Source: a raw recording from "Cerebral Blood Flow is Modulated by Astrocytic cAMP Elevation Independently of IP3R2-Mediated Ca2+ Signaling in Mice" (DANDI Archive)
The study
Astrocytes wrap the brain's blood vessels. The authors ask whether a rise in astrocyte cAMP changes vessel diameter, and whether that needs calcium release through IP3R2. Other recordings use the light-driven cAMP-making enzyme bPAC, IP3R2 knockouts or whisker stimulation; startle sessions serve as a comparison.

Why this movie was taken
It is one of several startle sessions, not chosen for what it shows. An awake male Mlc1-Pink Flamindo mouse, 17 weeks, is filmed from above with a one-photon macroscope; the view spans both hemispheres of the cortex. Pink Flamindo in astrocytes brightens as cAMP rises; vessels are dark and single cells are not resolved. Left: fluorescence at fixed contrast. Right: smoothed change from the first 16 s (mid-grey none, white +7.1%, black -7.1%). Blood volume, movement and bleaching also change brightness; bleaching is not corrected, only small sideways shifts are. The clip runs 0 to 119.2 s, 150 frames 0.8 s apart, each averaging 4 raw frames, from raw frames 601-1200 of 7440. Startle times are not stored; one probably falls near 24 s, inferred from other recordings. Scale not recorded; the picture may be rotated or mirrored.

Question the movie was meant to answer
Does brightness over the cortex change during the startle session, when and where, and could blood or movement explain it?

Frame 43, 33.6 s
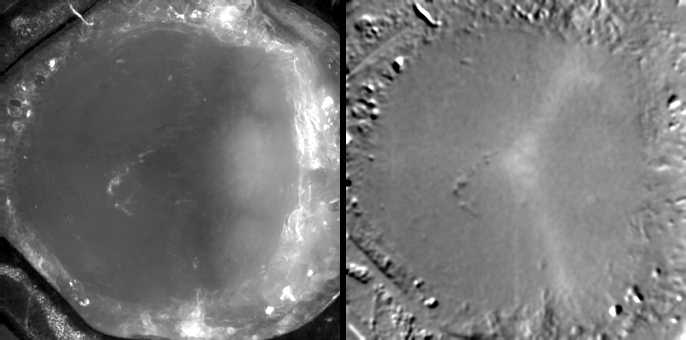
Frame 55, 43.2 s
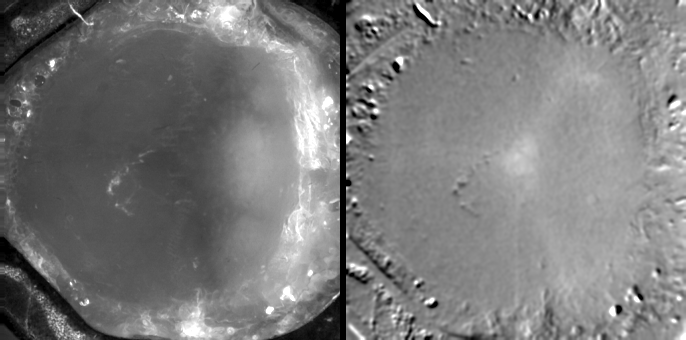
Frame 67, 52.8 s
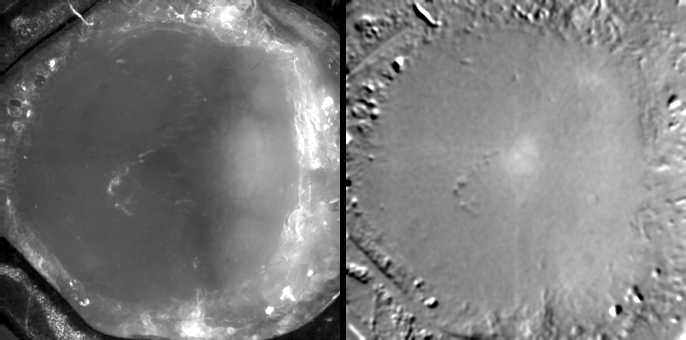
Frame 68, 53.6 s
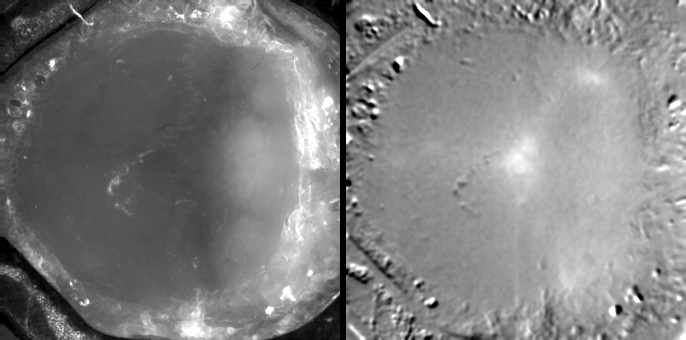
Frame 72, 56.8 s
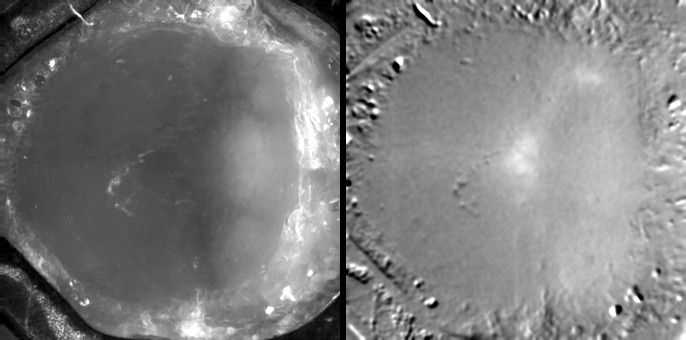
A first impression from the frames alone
The 20 s central remnant is erased by the end of the second response. Seen: the first response ends at a raised level (2.6-3.5%) that lasts until 52 s. The second response lifts the patch to about 6% from there, but its end takes the patch to about 0.5%, well below where it began. The third response also ends near 0.7%. If the remnant were astrocyte cAMP, a brief extra event should not remove it within 1.6 s. Inference: the structure has at least three states (full, partly emptied, emptied), and a second bout can release it from the middle one. That would be mechanical hysteresis in a compressible vein, or a brain position that sticks and then resets.

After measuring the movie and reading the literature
Slow afterglow over brain veins vanishes abruptly
In one mouse a faint glow left over the large veins at the back of the brain for about 20 seconds after a presumed startle vanished within two seconds as a second episode ended; less blood in the veins is the likeliest source, but blood was not measured and the clear vanishing was seen only once.

The step is real but was clearly seen once, and its cause was not measured. After a first bright episode at 24-32 s, the confluence of the large venous sinuses falls from 6.2% to 2.7%, rises to 3.5% near 40 s and decays to about 2.7% by 52 s. A second episode lifts it to 6.1%, and its end takes it from 4.7% to 0.5% in 1.6 s, with no recovery for about 40 s. The previous decay predicts 2.1-2.3%, leaving a deficit of about 1.7%, far beyond noise and stable over six ROI placements. The third episode does not end emptied, as the reader thought; it rebounds to 2.3%.

The window stretched by 0.5-1 px at about 26-27 s and did not move back: landmarks shift by 0.025 px or less across the erasure. A skull position that resets is therefore excluded; brain moving under the skull is not. Some 0.4-0.7% of the step is field-wide. Averaging could blur the timing but not make the lasting step.

Less blood in the sinus is the likeliest source. Five of five startle animals show a slow brightening over the sinuses, with little in flank cortex; three of three bouts here share a 6.1% peak whatever their start; and the loss seems too quick for cAMP clearance (inference). Published Pink Flamindo imaging found no detectable cAMP surge to a 10 s air puff. But the map evidence is weaker than I first reported. With no shared frames the fast and slow maps correlate 0.84, 0.18, 0.88, 0.50 and 0.74, a plain round blob does at least as well in two animals including this one, and a quiet map reaches 0.70 here. A common peak does not appear in other3 or other5.

Three states and hysteresis are not supported. Levels drift and form a continuum. The test needed is repetition: of two other animals with a bout starting on the tail, one shows a partial fall in a drifting trace and one the opposite, 2.5% against a predicted 0.4-0.7%. Bout-by-bout variation in the hump is at least as good an account as a reset.

Nearest work: loss of haemoglobin in large draining and meningeal veins on locomotion and dural constriction. What remains new is the slow hump at the confluence and one abrupt loss. The source paper could not be opened, only its record. The practical lesson: slow brightening over sinuses here should not be read as cAMP without a blood-volume control.

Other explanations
(1) Chance variation in the hump: post-bout dip and hump vary from bout to bout and bout 2 had no hump. For: erasure clear in 1 of 3 tail-starting bouts over three animals, opposite in one. Against: the existing tail should have persisted and did not. About 45% as the account of the step; compatible with a vascular source.
(2) Masking by an overfilled sinus over a persisting remnant. For: dips end bouts here and elsewhere. Against: no recovery in about 40 s. About 15%.
(3) Astrocyte cAMP remnant. For: 30-60 s time course, cAMP indicator, imperfect spatial match to the fast event. Against: confined near sinuses, gone in 1.6 s; a 10 s air puff gave no detectable cAMP surge in PMC6981284. About 10%.
(4) Skull/window sticking and resetting: the 0.5-1 px step is unchanged after 58 s. Under 5%. Brain relative to skull untested.
(5) Multi-state vein hysteresis: bout 2 ends below its start, but levels form a continuum and other3 goes the other way. About 8%.
(6) Global light change: explains 0.4-0.7%, not the focal excess.

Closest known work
Nearest: PMC11931294 (opened as passages): locomotion causes an early haemoglobin fall in the large vein draining to the sagittal sinus and in meningeal veins. Same: fast behaviour-linked loss of blood in large veins. Left as new: the slow hump at the confluence and its one abrupt loss, neither found in the passages read.
PMC4181491 (opened): most dural vessels constrict during locomotion (-11.2%); no history effect reported.
PMC6981284 (opened as passages): air-puff startle, no detectable Pink Flamindo surge; two-photon, no sinuses.

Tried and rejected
Right-panel clipping (up to 22% of patch pixels at peaks; left panel agrees). Repeated frames: none. Window movement: constant across the erasure. Smooth decay: misses by 1.7%. ROI choice: six agree. Discrete levels: continuum. My own map-correlation argument: cut back after the independent-frame, blob and quiet-map controls. Averaging and excerpt: averaging 4 frames (0.8 s) and spatial smoothing can blur or widen the event but not create a 1.7% lasting step; inspection used decoded 8-bit, resized frames. The excerpt is 600 of 7440 raw frames, so the bout sample is tiny and 'no rebound' covers only about 40 s. A check failed on an argument error, redone; a last search was refused.

